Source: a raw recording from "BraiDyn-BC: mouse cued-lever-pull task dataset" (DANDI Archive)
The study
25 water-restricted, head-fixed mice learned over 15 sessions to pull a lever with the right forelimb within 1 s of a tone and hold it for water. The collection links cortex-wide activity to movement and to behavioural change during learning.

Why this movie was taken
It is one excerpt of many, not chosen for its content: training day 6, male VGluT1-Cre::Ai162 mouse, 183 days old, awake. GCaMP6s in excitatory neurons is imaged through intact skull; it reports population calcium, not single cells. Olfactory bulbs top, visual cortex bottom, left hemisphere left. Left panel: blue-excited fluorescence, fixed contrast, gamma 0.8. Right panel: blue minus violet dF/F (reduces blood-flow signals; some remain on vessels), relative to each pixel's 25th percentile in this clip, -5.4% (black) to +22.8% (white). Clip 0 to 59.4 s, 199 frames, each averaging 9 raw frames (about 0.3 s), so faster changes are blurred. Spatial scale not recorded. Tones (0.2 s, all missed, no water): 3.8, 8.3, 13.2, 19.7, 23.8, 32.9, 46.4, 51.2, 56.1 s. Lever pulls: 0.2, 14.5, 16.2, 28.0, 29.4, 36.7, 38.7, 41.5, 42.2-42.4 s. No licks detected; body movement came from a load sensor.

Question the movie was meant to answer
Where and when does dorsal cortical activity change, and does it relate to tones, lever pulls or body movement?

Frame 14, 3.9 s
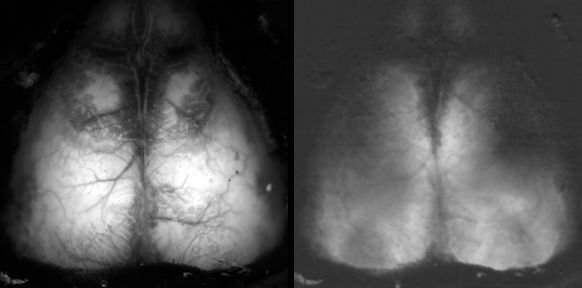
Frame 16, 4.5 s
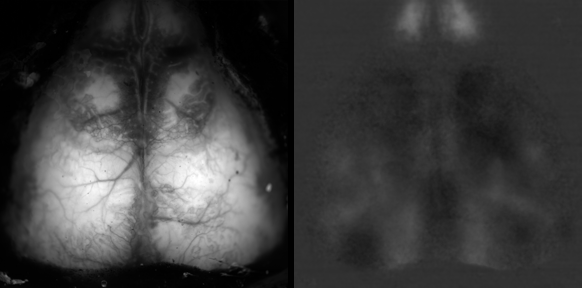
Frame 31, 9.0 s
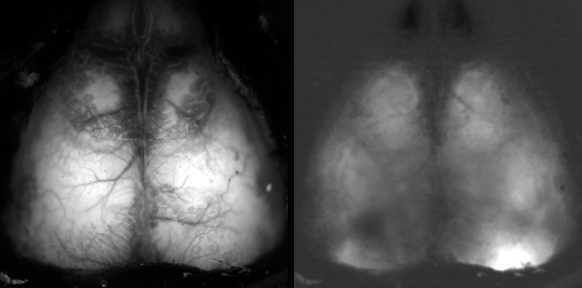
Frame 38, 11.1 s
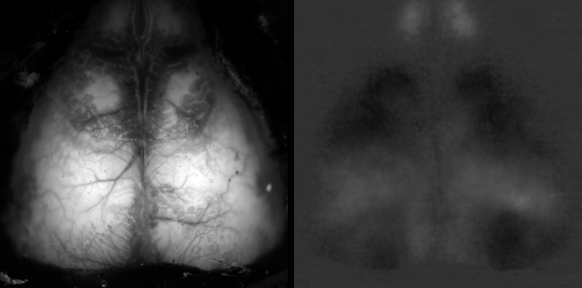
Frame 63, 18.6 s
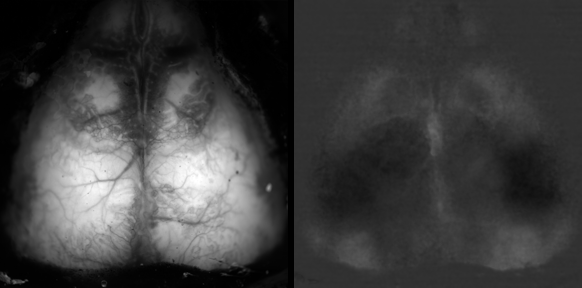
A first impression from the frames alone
Two nearly identical broad surges, 51 s apart, rise within one frame and are gone in 0.3-0.6 s. The frames at 3.9 and 55.2 s share one map: bright midline, broad visual and posterolateral cortex, and a weaker lateral sensorimotor zone. The second is larger and reaches the top of the display range. One follows a tone by 0.1 s and the other has no tone or pull, so the map does not need a sound. Per the notes, the uncorrected signal changes equally and brain motion is negligible. A repeated fixed map suggests an event type, such as an arousal volley, or an epileptiform-like discharge as known from some GCaMP6 lines (PMC5604087). The clip cannot separate these.

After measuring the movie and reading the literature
Brief midline-and-visual brain surges that recur across days
Twice in one minute the midline and back of this mouse's cortex lit up together for about half a second; similar patterns appear in its recordings from two other days, so this is more likely ordinary brain activity than a special event, although the second surge was unusually large and its cause is untested.

Two brief surges of population calcium activity occur at 3.9 s and 55.2 s, strongest in medial frontal, anterior retrosplenial and visual cortex and weaker in lateral sensorimotor cortex. They are real: uncorrected blue fluorescence shows the same size and map, image shift is below 0.05 px and no frames repeat.

The description needs trimming. The maps are alike (r 0.88; 0.95 for frames 14 and 186), not identical: the second adds a uniform lift of about 5% and frontal activity. Only 1 of the 2 rises within one frame. The first builds from frame 12, before the tone, so the tone did not start it. The first is ordinary in size; the second is the clip's outlier.

Similar maps occur in the same mouse as two events on day 1 and one on day 12, at r of at least 0.85. This fits an ordinary repertoire but does not mark an event type, because 12-15% of all frames find an equally good match on another day. Frame 14's strength matches those other days (2.7-4.1 against 4.0); frame 185's, 4.9, exceeds them. Across this mouse's three clips, prominences of narrow peaks trail off continuously from 17.4 and 14.7 to 11.7%. I therefore read frame 185 as the top of a continuous range, at about 0.65.

An epileptiform origin is unlikely, not excluded. Published events exceed 0.1 Hz, form a cluster and are mostly antero-lateral. This mouse has two in a minute, medial and posterior, with no cluster. The source paper reports no aberrant short, large events, in a figure I could not see. Against my reading, mice 63 and 66 of the same genotype do show separate groups of large narrow peaks, 14 and 8 in a minute. Their nature is untested.

The cause is untested. Movement was high around both surges, but movement and mean activity are unrelated over this clip. Pupil, face video and field potential were not available.

Processing: averaging nine raw frames widens and dilutes events and cannot create a 15% surge, but it hides true width and order of onset. The pixelwise 25th-percentile baseline is set per clip, so amplitude comparison across days is approximate, and clipping slightly understates frame 185. A one-minute excerpt cannot give a reliable rate.

The nearest paper opened describes visual-retrosplenial correlation rising with motion. What remains new is one large instance in one mouse: low novelty. A session-wide 30 Hz event histogram with pupil and face video would decide.

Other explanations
Tests a discharge claim needs and that could not be run: field potential, raw 30 Hz width, whole-session event histogram.
1) Epileptiform discharge. About 0.12. For: 185 is >10% dF/F, brief and bilateral, twice the next peak of its clip. Also for, and against my first draft: two other mice of this genotype DO show a separate group of large narrow peaks: mouse 63, 14 peaks of 15-27% in 59.4 s (0.24 Hz; next 8.3%), mouse 66, 8 peaks of 12-23% (0.13 Hz; next 4.8%). These meet the published rate and size, though ordinary bursts are possible. Against, for this mouse: 2 events (0.03 Hz), only 1 outlying; no gap across its three clips; the maps are medial and posterior, while published events are mostly antero-lateral, though sometimes visual or retrosplenial. The source authors report no aberrant events.
2) Tone response. About 0.04. Surges of this kind near 1 of 9 tones, and that one began before it; frame 185 precedes a tone by 0.9 s.
3) Two unrelated frames alike by chance. About 0.12. For: other pairs match as well and 12-15% of frames recur across days as well. Against: best-matching pair of event peaks.
4) Blood flow, motion, illumination, splice or display. About 0.03.
5) Brief sleep intrusion. About 0.03: map resembles a REM description, but the last lever pull was 13 s before the second surge, so waking is from the record, not shown at that moment.
Movement or arousal is a cause within the best explanation, not a separate rival.

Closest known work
Nearest: PMC10174627 (opened): visual, retrosplenial and core somatosensory domains become more correlated during motion in young GCaMP6s mice. Same area pairing; correlations, not single events. What remains new is only one large single instance in one adult mouse, cause unknown.
PMC5604087 (opened): large brief epileptiform events in some GCaMP6 lines. Same: >10% dF/F, brief, bilateral. Differs: >0.1 Hz, distinct cluster, mainly antero-lateral; Slc17a7-Cre;Ai95 0/7; Ai162 not in the passages read.
PMC12307678 (opened): source; reports no aberrant events.
PMC9722264 (opened): Emx1-Cre x Ai162 mice, no epileptiform activity seen. Same reporter, other driver.
PMC9653484 (opened): transient retrosplenial-visual activation in REM sleep. Similar areas; different state.
PMC11116703 (opened): posterior-medial coactivation dominates deep anaesthesia.
PMC5648115 (opened): awake cingulate, retrosplenial and visual calcium networks.

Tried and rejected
Motion, blood-flow correction, duplicates as sources. Tone alignment in five task clips: no consistent rise of the map. Movement bins: no relation in this clip. Map search in three other mice: nothing above 0.75, alignment too crude. Control templates: sideways, upward and flipped fail, but 10-20 px downward shifts match nearly as well. Every frame as template: cross-day recurrence is common, so it does not single out an event type. My first-draft claims that both amplitudes match other days, and that the pooled points show no separate cluster, were withdrawn. Claim that surges in mice 63 and 66 have different maps also withdrawn, since alignment was crude. Ten searches gave no paper plotting the same single-event map; not evidence of absence.

